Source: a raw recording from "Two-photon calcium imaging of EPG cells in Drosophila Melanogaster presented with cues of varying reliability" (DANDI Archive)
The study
Head-fixed flies walk on an air-supported ball with a bright stripe and/or wind as direction cues. The authors ask how cue reliability shapes the head-direction signal, and how cues are combined and learned.

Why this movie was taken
It is one recording of many, not chosen for what it shows. Adult female fly 45 (60D05/GCaMP7f) has wind as its only direction cue, in closed loop (it moves with the fly's own turns), before a block pairing stripe and wind. EPG compass neurons are imaged in the protocerebral bridge, a row of glomeruli running across the frame; each half maps the full circle of directions. GCaMP7f brightens with calcium. Top: fluorescence, mean of 12 planes. Bottom: rise above each pixel's 20th percentile in this clip; leftover brain movement also shows. 183 frames, 0 to 59.49 s, about 0.33 s apart, 3 volumes averaged per frame; motion-corrected in plane, smoothed, fixed contrast. Scale not recorded; view may be rotated or mirrored. Ball heading (cumulative degrees, sampled every 1.5 s): within 2 of 0 until 30 s, 38 at 36 s, -22 at 39 s, -33 at 42 s, about -17 at 43.5-48 s, 5 from 49.5 s.

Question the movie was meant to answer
Where along the bridge is EPG activity, and does its position or strength change over time or with the fly's turning?

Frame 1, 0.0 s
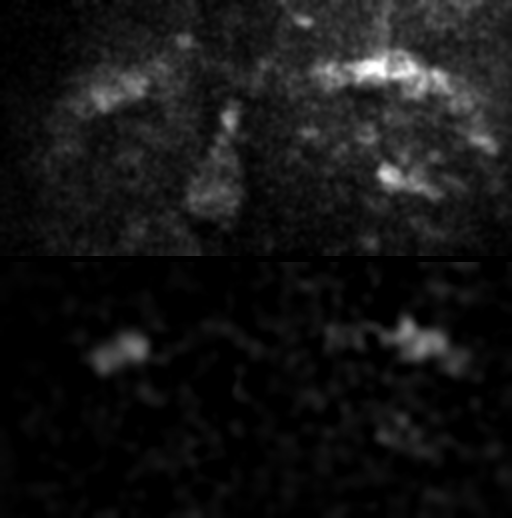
EPG neurons are the fly's compass cells. From other work, each takes input in one wedge of the ellipsoid body and sends its axon to a glomerulus of the protocerebral bridge. Because the two bridge halves each map the full circle, one bump of activity in the ellipsoid body appears as two in the bridge (PMC5440168). Recurrent excitation and broad inhibition, partly through Delta7 neurons, sustain the bump. PEN neurons move it when the fly turns, and ring neurons carrying sensory cues, here wind (PMC12724720), anchor it to the world. The recording asks whether that bump holds still, moves or changes strength when wind is the only direction cue.

The compass already holds a bump in each half: calcium is above baseline in a short run of glomeruli near the middle of the dimmer half, and in another near the middle of the brighter half. These are probably paired copies of one heading. The brightest glomeruli in raw fluorescence, nearer the midline in the brighter half, show little rise, so their glow is mostly baseline, perhaps from GCaMP7f level or imaging depth. Labelled structures below the bridge, probably other neurites or cell bodies, rise only weakly. The ball heading is near zero, so the fly is barely turning, and this bump represents a held direction.

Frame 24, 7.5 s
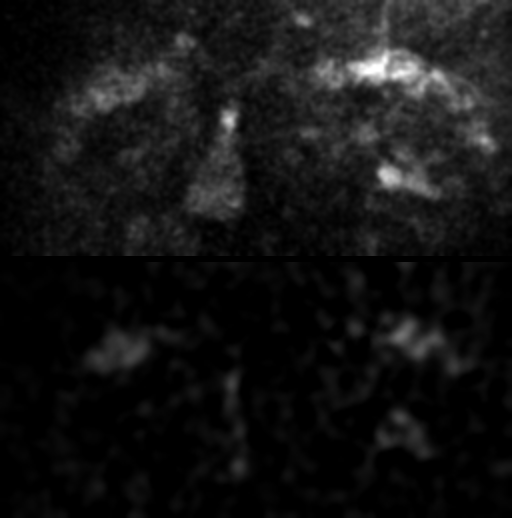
The compass is changing strength while keeping its heading. The paired bumps weaken by about 2.6 s, partly recover near 3.9 to 4.6 s, and almost vanish at 4.9 to 5.2 s. The brighter-half copy flashes back alone at 5.6 s, and both are faint again at 5.9 to 6.5 s. They return by 7.5 s in roughly the same glomeruli, weaker than at the start. Apart from that flash, both halves rise and fall together, supporting the idea that they are copies of one ellipsoid body bump.

Ball heading stays near zero, so no turn needs to be tracked. In other work, EPG activity falls when flies stand still, so the fluctuation may reflect behavioural state, though walking speed is not given. The heading probably survives as weak activity or subthreshold bias in the recurrent network, or the steady wind input re-creates the bump at the same place; this movie cannot separate these.

The structures below the brighter half no longer rise only weakly. They stay raised near 4.9 s while the bump is faint, so they do not simply follow it; residual brain movement may contribute.

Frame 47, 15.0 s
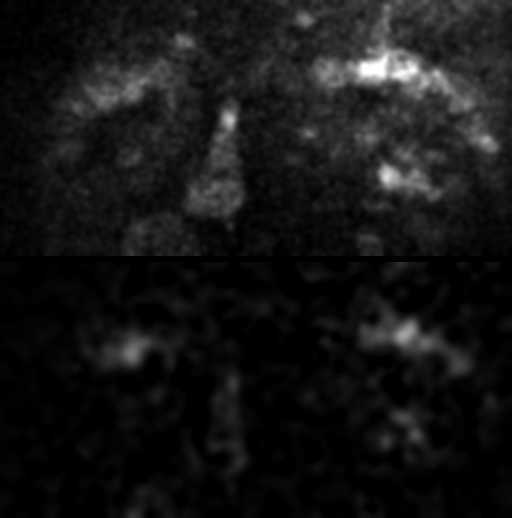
The compass drops its bump for a moment and recovers it without losing its heading. The EPG bumps keep an uneven but steady strength from 7.5 to 10.8 s, nearly disappear from both halves of the bridge in a single sample at 11.1 s, are back at 11.4 s and are brighter at 15.0 s than at 7.5 s. This return to the same glomeruli while the ball stays near zero fits a retained or wind-restored heading, but does not say which. So short a dip, close to the limit of what GCaMP7f can follow, is weaker evidence than the loss near 5 to 6 s; a brief drop in shared drive, more inhibition or a small movement in depth could all cause it.

After recovery, activity in the brighter half also includes glomeruli nearer the midline, and the dimmer half's peak lies slightly toward the midline. A rotating heading should carry both copies the same way along the bridge, so these opposite changes suggest broadening or reweighting.

The structures below the brighter half also fade at the dip and return with the bump, so they may partly share its drive or its movement.

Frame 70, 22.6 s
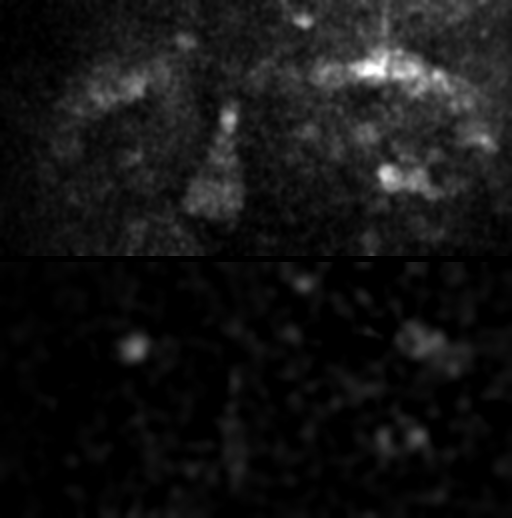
The compass keeps its heading while the EPG bump weakens and then narrows. Both copies dip for one sample at 16.7 s, the brighter one to under half its usual rise, and are back by 17.0 s in the same place. Activity in the brighter half spreads across several glomeruli toward the midline through 19.0 s. That inner portion is largely lost by 19.9 s, leaving a compact, weaker patch farther out at 22.6 s. In the dimmer half, the peak fades by 19.0 s, then gathers into a small spot in nearly the same place. With this anchor steady and the ball near zero, the outward change opposite looks like loss of the earlier broadening, not rotation. Stronger lateral inhibition, perhaps through Delta7 neurons, or lower shared drive could narrow the bump.

The bump is never lost for longer than that one sample, unlike near 5 to 6 s, so recurrent excitation plus wind input probably keeps it above threshold.

The structures below the brighter half rise mainly around their edges, and a spot above the bridge appears late. Both suggest a slight shift of the brain, possibly in depth, which could exaggerate the narrowing and weakens my earlier idea of shared drive.

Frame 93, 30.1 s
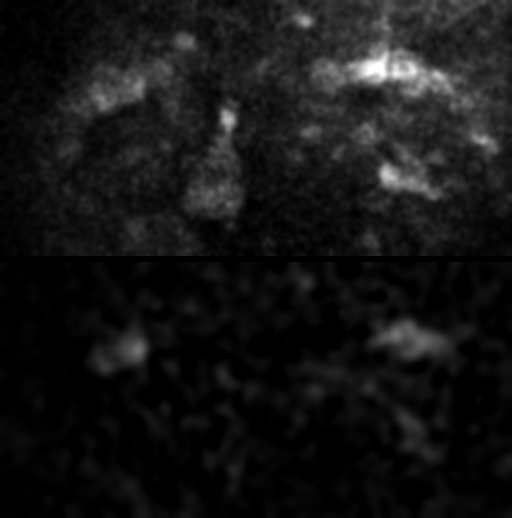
The compass holds the same heading up to the end of the still period, while its EPG bump recovers strength and widens. Both copies fade together at 24.5 s, the dimmer one almost completely. In the brighter half, activity spreads inward over several glomeruli by 25.2 s, contracts and weakens by 27.5 s, then strengthens again by 28.8 s. The dimmer half is already faint at 23.9 s, still faint at 25.2 s and back by 25.5 s. The two halves therefore share their main dip but not its exact time course; unequal input to left- and right-projecting EPGs, the weaker signal of the dimmer half, or a shift in depth could separate them.

By 30.1 s the dimmer half has an added outer lobe and the brighter half reaches nearer the midline. These changes run the same way along the bridge, as a rotation would, but the dimmer half's peak stays put and the ball is near zero, so widening or slight drift is more likely than a tracked turn.

The structures below fade while the bump is strong, further weakening the idea of shared drive.

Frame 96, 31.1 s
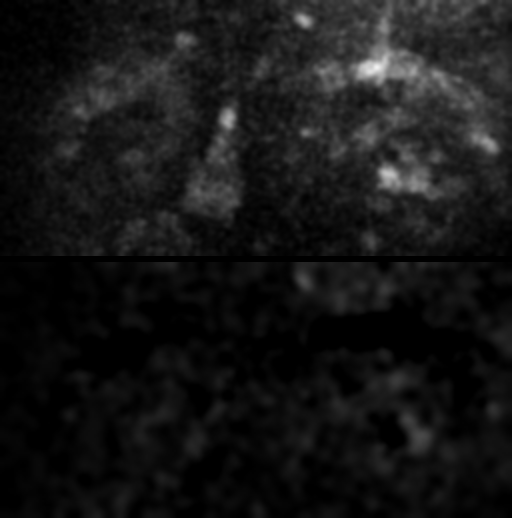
The compass bump first slides slightly along the bridge, then collapses in both halves. At 30.4 s, activity in the dimmer half is centred on its outer lobe, while activity in the brighter half lies nearer the midline. Both copies have moved the same way along the bridge, so a small rotation of the heading signal now looks more likely than the widening I favoured at 30.1 s. Whether it tracks a turn or is drift is unclear, because the ball turns only about 5 degrees between 30 and 31.5 s.

By 30.7 s both bumps are nearly gone. At 31.1 s even the bright baseline glomeruli have dimmed, and much of the bridge lies below its usual low level. This is a deeper loss than the bump alone, quick enough for EPG firing to have stopped while GCaMP7f decays, probably through lost shared drive or broad inhibition. The cluster below changes shape and a spot above the bridge brightens, so a shift in depth may exaggerate the drop.

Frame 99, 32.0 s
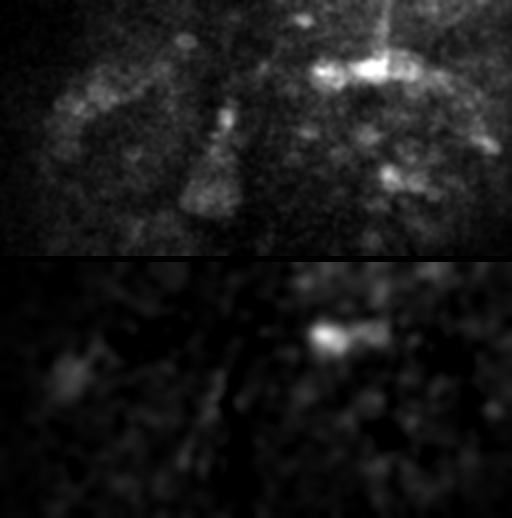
The compass comes out of its collapse with the bump in a new place. EPG calcium stays low across both halves through 31.4 s. At 31.7 s a faint rise begins in an inner glomerulus of the brighter half, near but not at the midline, and by 32.0 s it is strongly active, with a weaker shoulder just outward. In the dimmer half, a faint patch appears toward the outer end. Both copies thus lie two to three glomeruli farther along in the direction of the slide at 30.4 s, as a rotated heading should, and such matched, local brightening is hard to explain by brain movement alone.

The earlier losses ended near the old heading; this one did not, so silence does not always preserve it. If one glomerulus stands for about 45 degrees, the heading signal has jumped roughly 90 to 135 degrees, yet the ball reads only 6 degrees at 31.5 s and 13 at 33 s. PEN input from this small turn could set the direction of the move but hardly its size. The circuit more likely re-formed its bump at a new site when activity resumed, with a changed offset between bump and heading.

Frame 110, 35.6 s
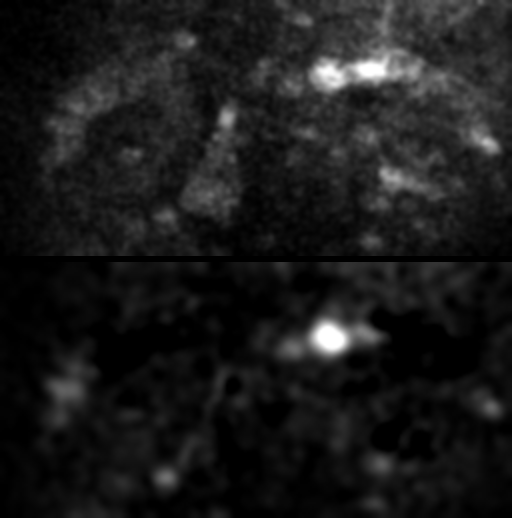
The compass rebuilds its bump at the new heading and makes it much stronger. By 32.7 s the inner glomerulus of the brighter half has lost more than half its rise and the dimmer copy has vanished. The same glomerulus recovers from 33.0 s and reaches its greatest strength so far at 35.6 s. Its dimmer copy returns more slowly, now slightly farther outward. Recurrent excitation among EPGs probably rebuilds the bump, helped by drive linked to movement: the ball turns steadily, from 13 degrees at 33 s to 22 at 34.5 s and 38 at 36 s.

At 35.6 s a weaker glomerulus also lights up nearer the midline, which together with the outward step in the dimmer half is the small rotation this turn should produce. The outer end of this half also brightens; since each half maps a full circle, this may be the bump wrapping around. Glomeruli that carried the old heading fall below baseline, consistent with inhibition through Delta7 neurons, or simply lost excitation. Spots below the bridge also rise, so some brain movement contributes.

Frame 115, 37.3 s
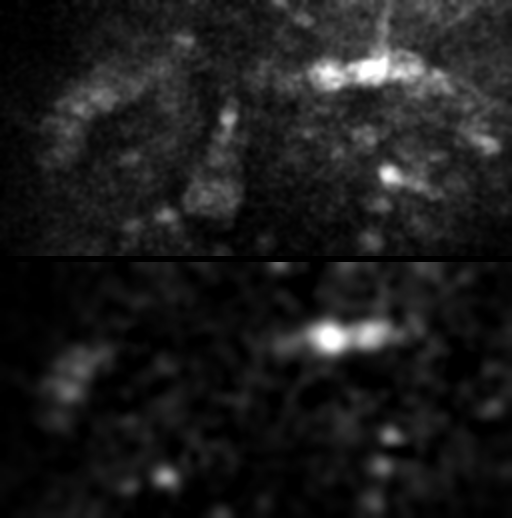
The compass starts rotating its heading signal back toward the earlier direction. In the brighter half, the bump stays strongest in the glomerulus that led at 35.6 s, but EPGs in the next glomerulus outward gain calcium steadily and nearly match it by 36.9 s. The weak inner glomerulus and the outer-end patch fade, as they should if that patch was the bump wrapping around. In the dimmer half, activity spreads toward the midline. Both copies thus shift the same way along the bridge, opposite to the earlier move.

The ball goes from 38 degrees at 36 s to -22 at 39 s, so PEN neurons probably push the bump as the fly turns back, with wind helping. The leading glomerulus may stay bright partly because GCaMP7f decays slowly.

The suppressed old-heading glomeruli return toward baseline by 36.9 s, probably as inhibition shifts with the bump. The bump weakens at 37.3 s as a spot appears below, so brain movement may contribute.

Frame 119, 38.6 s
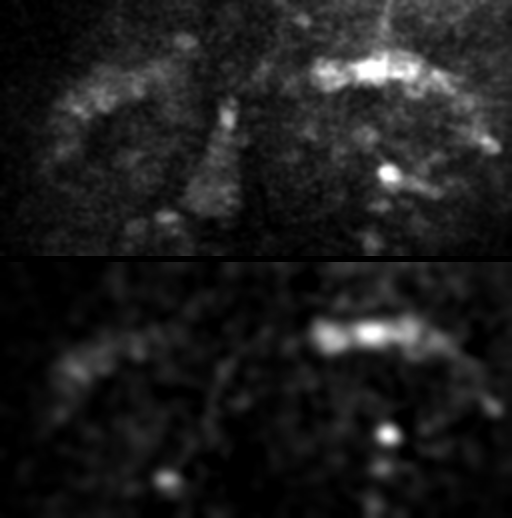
The compass briefly swings back, then rotates its heading toward the old direction in a quick step. At 37.6 to 37.9 s, EPG activity in the brighter half returns to the inner leading glomerulus, with a weak rise nearer the midline, so the rotation I described at 37.3 s was not continuous. By 38.2 s the next glomerulus outward has nearly caught up, and by 38.6 s it leads, with weaker activity in several glomeruli beyond it. The dimmer copy meanwhile shifts and spreads toward the midline, the matching direction for one rotating heading.

The ball swings from 38 to -22 degrees between 36 and 39 s, so PEN input from this turn probably drives the step. Lingering GCaMP7f calcium in the former leader probably adds to the broad bump.

The outer-end patch now brightens as the bump moves outward, weakening my wraparound explanation; with a spot below also brightening, a depth shift may contribute.

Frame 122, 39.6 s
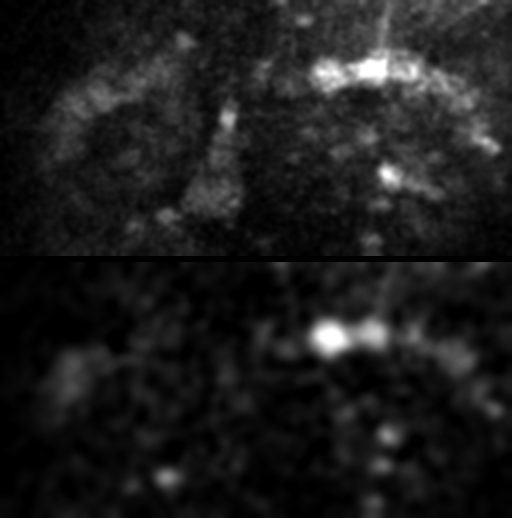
The compass only partly holds its step toward the old heading: the EPG bump weakens and spreads, then re-forms in the inner glomerulus that led at 35.6 s. In the brighter half, calcium at 38.9 s is low and stretched over many glomeruli. By 39.2 s the inner one leads again, with a separate weaker rise farther out and a dip between them. By 39.6 s the inner one is much stronger and the outer activity fades without disappearing. The dimmer copy also spreads faintly, then gathers toward its outer end, the matching place.

The return of the inner site does not fit simple tracking, since the ball reads -22 degrees at 39 s and is still -18 at 40.5 s. Two sites may be competing, for example turn-driven PEN input toward the outer glomeruli against recurrent excitation that sustains the inner one. A brief turn between ball samples is also possible. The spot below dims as the bump recovers, so brain movement alone is unlikely to explain the return.

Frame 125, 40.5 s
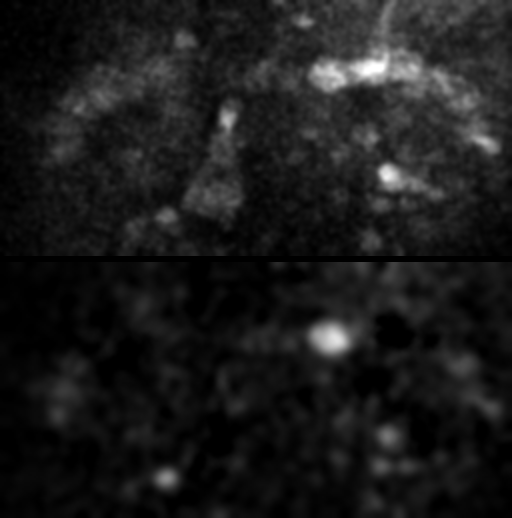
The compass keeps two sites active while the inner heading leads, and its EPG bump narrows there to essentially one glomerulus in the brighter half. The next glomerulus outward loses its calcium over about 0.9 s, probably as GCaMP7f decays after firing there dropped, and those just beyond it fall to baseline or below by 40.5 s. Toward the outer end of the same half, however, a weaker rise persists at about a third of the leader's. The leader itself dims slightly, so the bump narrows without gaining strength. This pattern fits broad inhibition, perhaps through Delta7 neurons, clearing the glomeruli between while recurrent excitation holds the inner site. A dark patch below the bridge suggests that brain movement deepens the apparent suppression.

The dimmer copy fades but stays near its outer end, the matching place. The ball reads -22 degrees at 39 s and -18 at 40.5 s, so the inner site, which led when the ball was near 38, is not following the turn by itself; the outer rise is where a bump that tracked it would lie.

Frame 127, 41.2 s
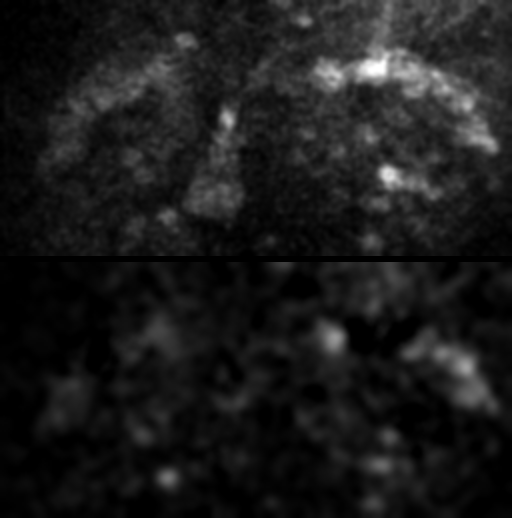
The compass now moves its EPG activity to a distant part of the ring. In the brighter half, the inner glomerulus loses about half its calcium rise by 40.9 s. Meanwhile the outer glomeruli, weakly active at 40.5 s, brighten and by 41.2 s form a broad band reaching back toward mid-half. The glomeruli between stay at or below baseline, so the bump jumps rather than slides: one site fades, probably with lingering GCaMP7f calcium, while the other strengthens.

In the dimmer half, the outer patch weakens and a faint rise appears nearer the midline, the matching shift for a rotated heading. This is also the direction expected from the ball, which turns from -18 degrees at 40.5 s to -33 by 42 s. Turn-driven PEN input or the wind cue may now be overcoming the inner site. The shift is much larger than 15 degrees, so it looks like one site giving way to another rather than a smooth rotation. A diffuse rise above the bridge suggests that slight brain movement also contributes.

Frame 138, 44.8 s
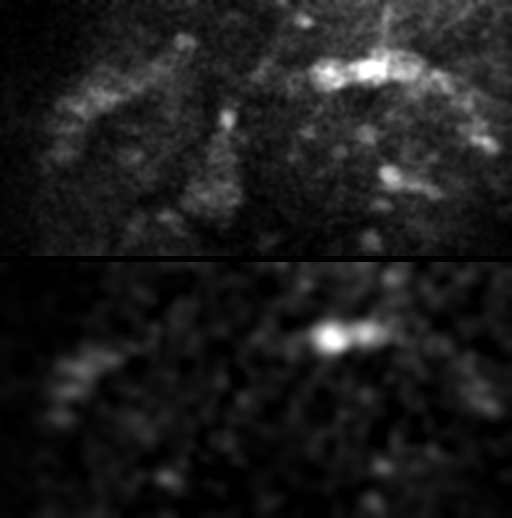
The compass completes its swing to the outer site, then brings the inner heading back as a strong EPG bump. In the brighter half, the outer band dominates from about 41.2 to 42.2 s and still matches the inner site at 42.8 s, while the inner glomerulus nearly loses its calcium, lowest at 42.2 s. The inner one then recovers through 43.5 s as the outer glomeruli weaken. At 44.1 s calcium is low and spread along most of this half, but by 44.8 s it gathers in the inner glomerulus and its next outward neighbour, probably as recurrent excitation and broad inhibition re-form one bump. The dimmer copy, first split between its inner and outer ends, strengthens and reaches inward from the outer end, the matching place.

The outermost activity comes when the ball is at its extreme, -33 degrees at 42 s, and the return follows its turn back to about -17 by 43.5 s. The compass is therefore probably tracking the direction of these turns, though the bump moves farther than a turn of about 16 degrees would require. Because the two ends of each half adjoin on the ring, "distant part of the ring" at 41.2 s may also have overstated the separation.

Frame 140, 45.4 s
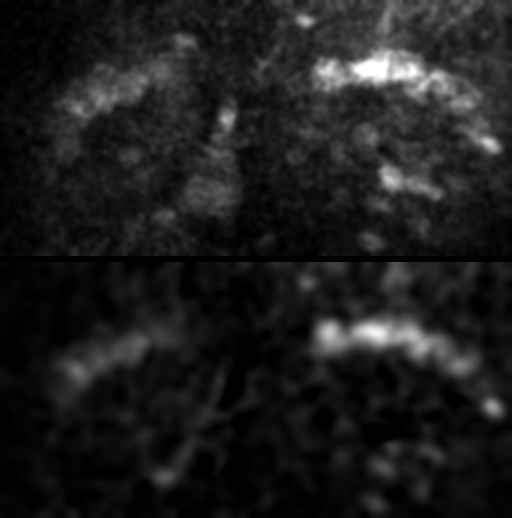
The compass loses the sharp bump it had just rebuilt, as EPG activity spreads over nearly the whole bridge. In the brighter half, the inner glomerulus still leads at 45.1 s while calcium rises weakly in a chain of glomeruli out to the far end. By 45.4 s the inner one has dimmed, its outward neighbour leads, and the chain is much brighter. The dimmer copy spreads toward the midline as its outermost end fades. The two peaks thus shift in matching directions, toward the old heading, so the control by the inner heading I described at 44.8 s was brief.

With most of the ring active, the heading signal is ambiguous. Ball heading stays about -17 degrees, so no sampled turn explains it. Shared drive may have risen faster than broad inhibition could confine it, or the wind cue may be pulling on a mismatched bump; a fast sweep blurred by lingering GCaMP7f calcium is also possible. A neurite and altered spots below suggest that brain movement adds to the change.

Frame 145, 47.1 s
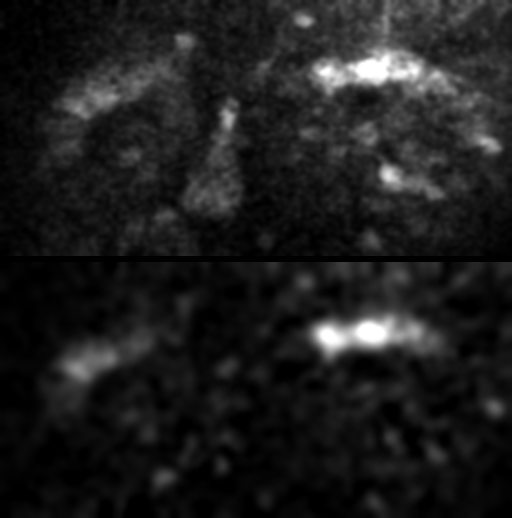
The compass pulls its spread activity back into one strong bump, between the old heading and the inner one. At 45.8 s, EPG activity in the brighter half first leans farther outward, with the peak near mid-half, while the dimmer copy reaches toward the midline. These matching shifts support a brief sweep toward the old heading over the purely diffuse rise I also considered. From 46.1 s the inner glomerulus and its outward neighbour regain calcium as the outer chain fades. By 47.1 s these two dominate, with the neighbour slightly ahead and the next glomerulus still active, and the dimmer copy is strongest in its outer half.

Unlike the narrowing at 40.5 s, the bump gains strength as its flanks fall. This is what recurrent excitation plus broad inhibition, perhaps through Delta7 neurons, should produce. Sampled ball heading stays near -17 degrees, between its extremes of 38 and -33, and the bump too lies between the places it held at those times. That fits a heading signal tracking turns with a shifted offset, with extra wandering around its place. The neurite below fades by 46.4 s, before the main gain in strength, so brain movement alone is unlikely to explain it.

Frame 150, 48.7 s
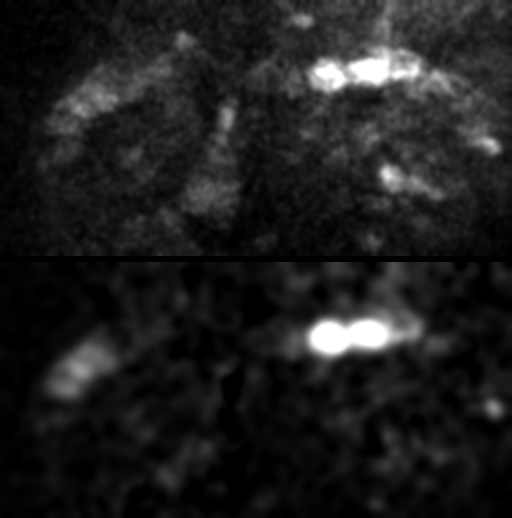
The compass makes another brief excursion toward the old heading, then returns to the inner heading with a stronger EPG bump. In the brighter half, the inner glomerulus and its outward neighbour share a compact bump through 47.7 s. By 48.0 s the inner one has dimmed sharply, the neighbour leads and the next glomerulus outward has joined it, while the dimmer copy reaches toward the midline. The inner one partly recovers at 48.4 s, and by 48.7 s it is at least as bright as its neighbour and the outer chain has faded. The dimmer copy gathers and moves outward, the matching place.

The ball goes from about -17 degrees at 48 s to 5 by 49.5 s, the turn direction that earlier accompanied an inward shift. PEN drive from this turn may therefore push the return, with recurrent excitation sharpening it. The outward excursion has no sampled turn to explain it, though a brief one could be missed. The neurite between the halves darkens late, so some brain movement contributes.

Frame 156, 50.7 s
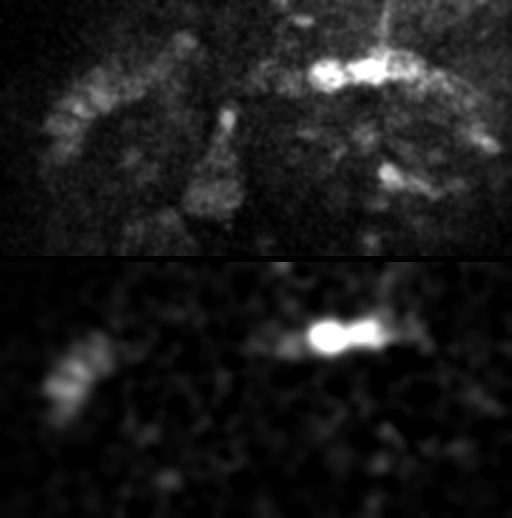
The compass now holds its heading: for two seconds the EPG bump stays strong on the inner glomerulus of the brighter half and its outward neighbour, with none of the earlier outward excursions. It shifts slightly inward, as the neighbour and the weak shoulder beyond it lose calcium while the inner glomerulus stays bright. The dimmer copy extends a little farther outward, the matching direction. The small shift fits PEN drive from the turn that brought the ball to 5 degrees by 49.5 s, partly delayed by GCaMP7f decay, and recurrent excitation with broad inhibition probably holds the bump afterwards.

This is the clearest support yet for a changed offset: the ball is back near its value in the still period, yet the bump occupies different glomeruli. Wind, which should have returned to nearly its earlier direction, has not restored the old mapping.

The spot at the outer end of the brighter half fades while the inner glomerulus stays strong, further weakening my wraparound idea.

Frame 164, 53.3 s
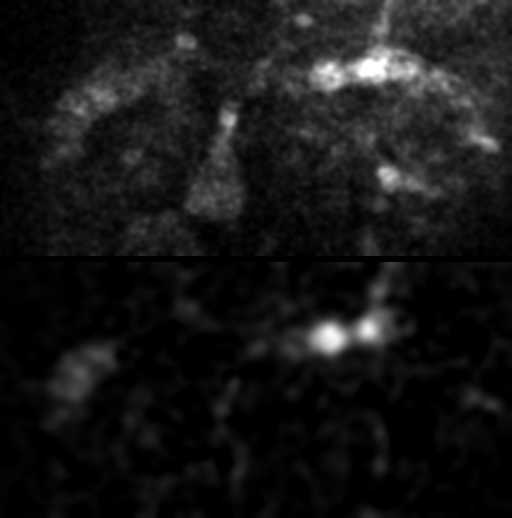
The compass keeps its new heading while the EPG bump loses strength. In the brighter half, the inner glomerulus and its outward neighbour stay strongly active through about 52.0 s, then both dim by 53.3 s. The weak shoulder toward the midline fades with them, and the dimmer copy weakens in much the same glomeruli. Because both copies fall without a clear matched shift, this is a loss of drive rather than a rotation.

Ball heading stays at 5 degrees, so turn-related PEN input has probably dropped. As in the still period, lower locomotor drive could explain the fading, though walking speed is not given. The decline is slower than the collapse near 31 s, so EPG firing has probably been reduced rather than stopped.

The bump still does not return to its old glomeruli, so the changed offset outlasts the turn. A process above the bridge and faint outlines below brighten late, so brain movement may add to the dimming.

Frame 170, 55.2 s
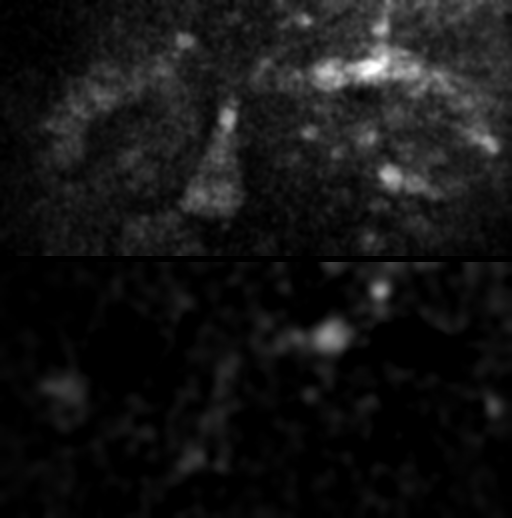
The compass narrows its heading signal to one glomerulus, then lets it fade. In the brighter half, the inner glomerulus briefly regains strength at 53.6 to 53.9 s, so the loss of drive I described at 53.3 s was not steady. Its outward neighbour partly recovers at 54.3 s but has lost its rise by 54.6 s. The inner one then dims through 55.2 s, while a weak shoulder remains toward the midline. The dimmer copy loses its midline side early and fades near its outer end. The two copies thus lean slightly the same way along the bridge, farther from the old heading.

Ball heading stays at 5 degrees, so this lean is probably drift or uneven fading rather than a tracked turn. Falling shared drive would leave only the best-supported EPGs above threshold. The outward glomeruli drop below baseline, as broad inhibition could cause, but the process above the bridge resolves into a bright spot, so a depth shift probably exaggerates that loss.

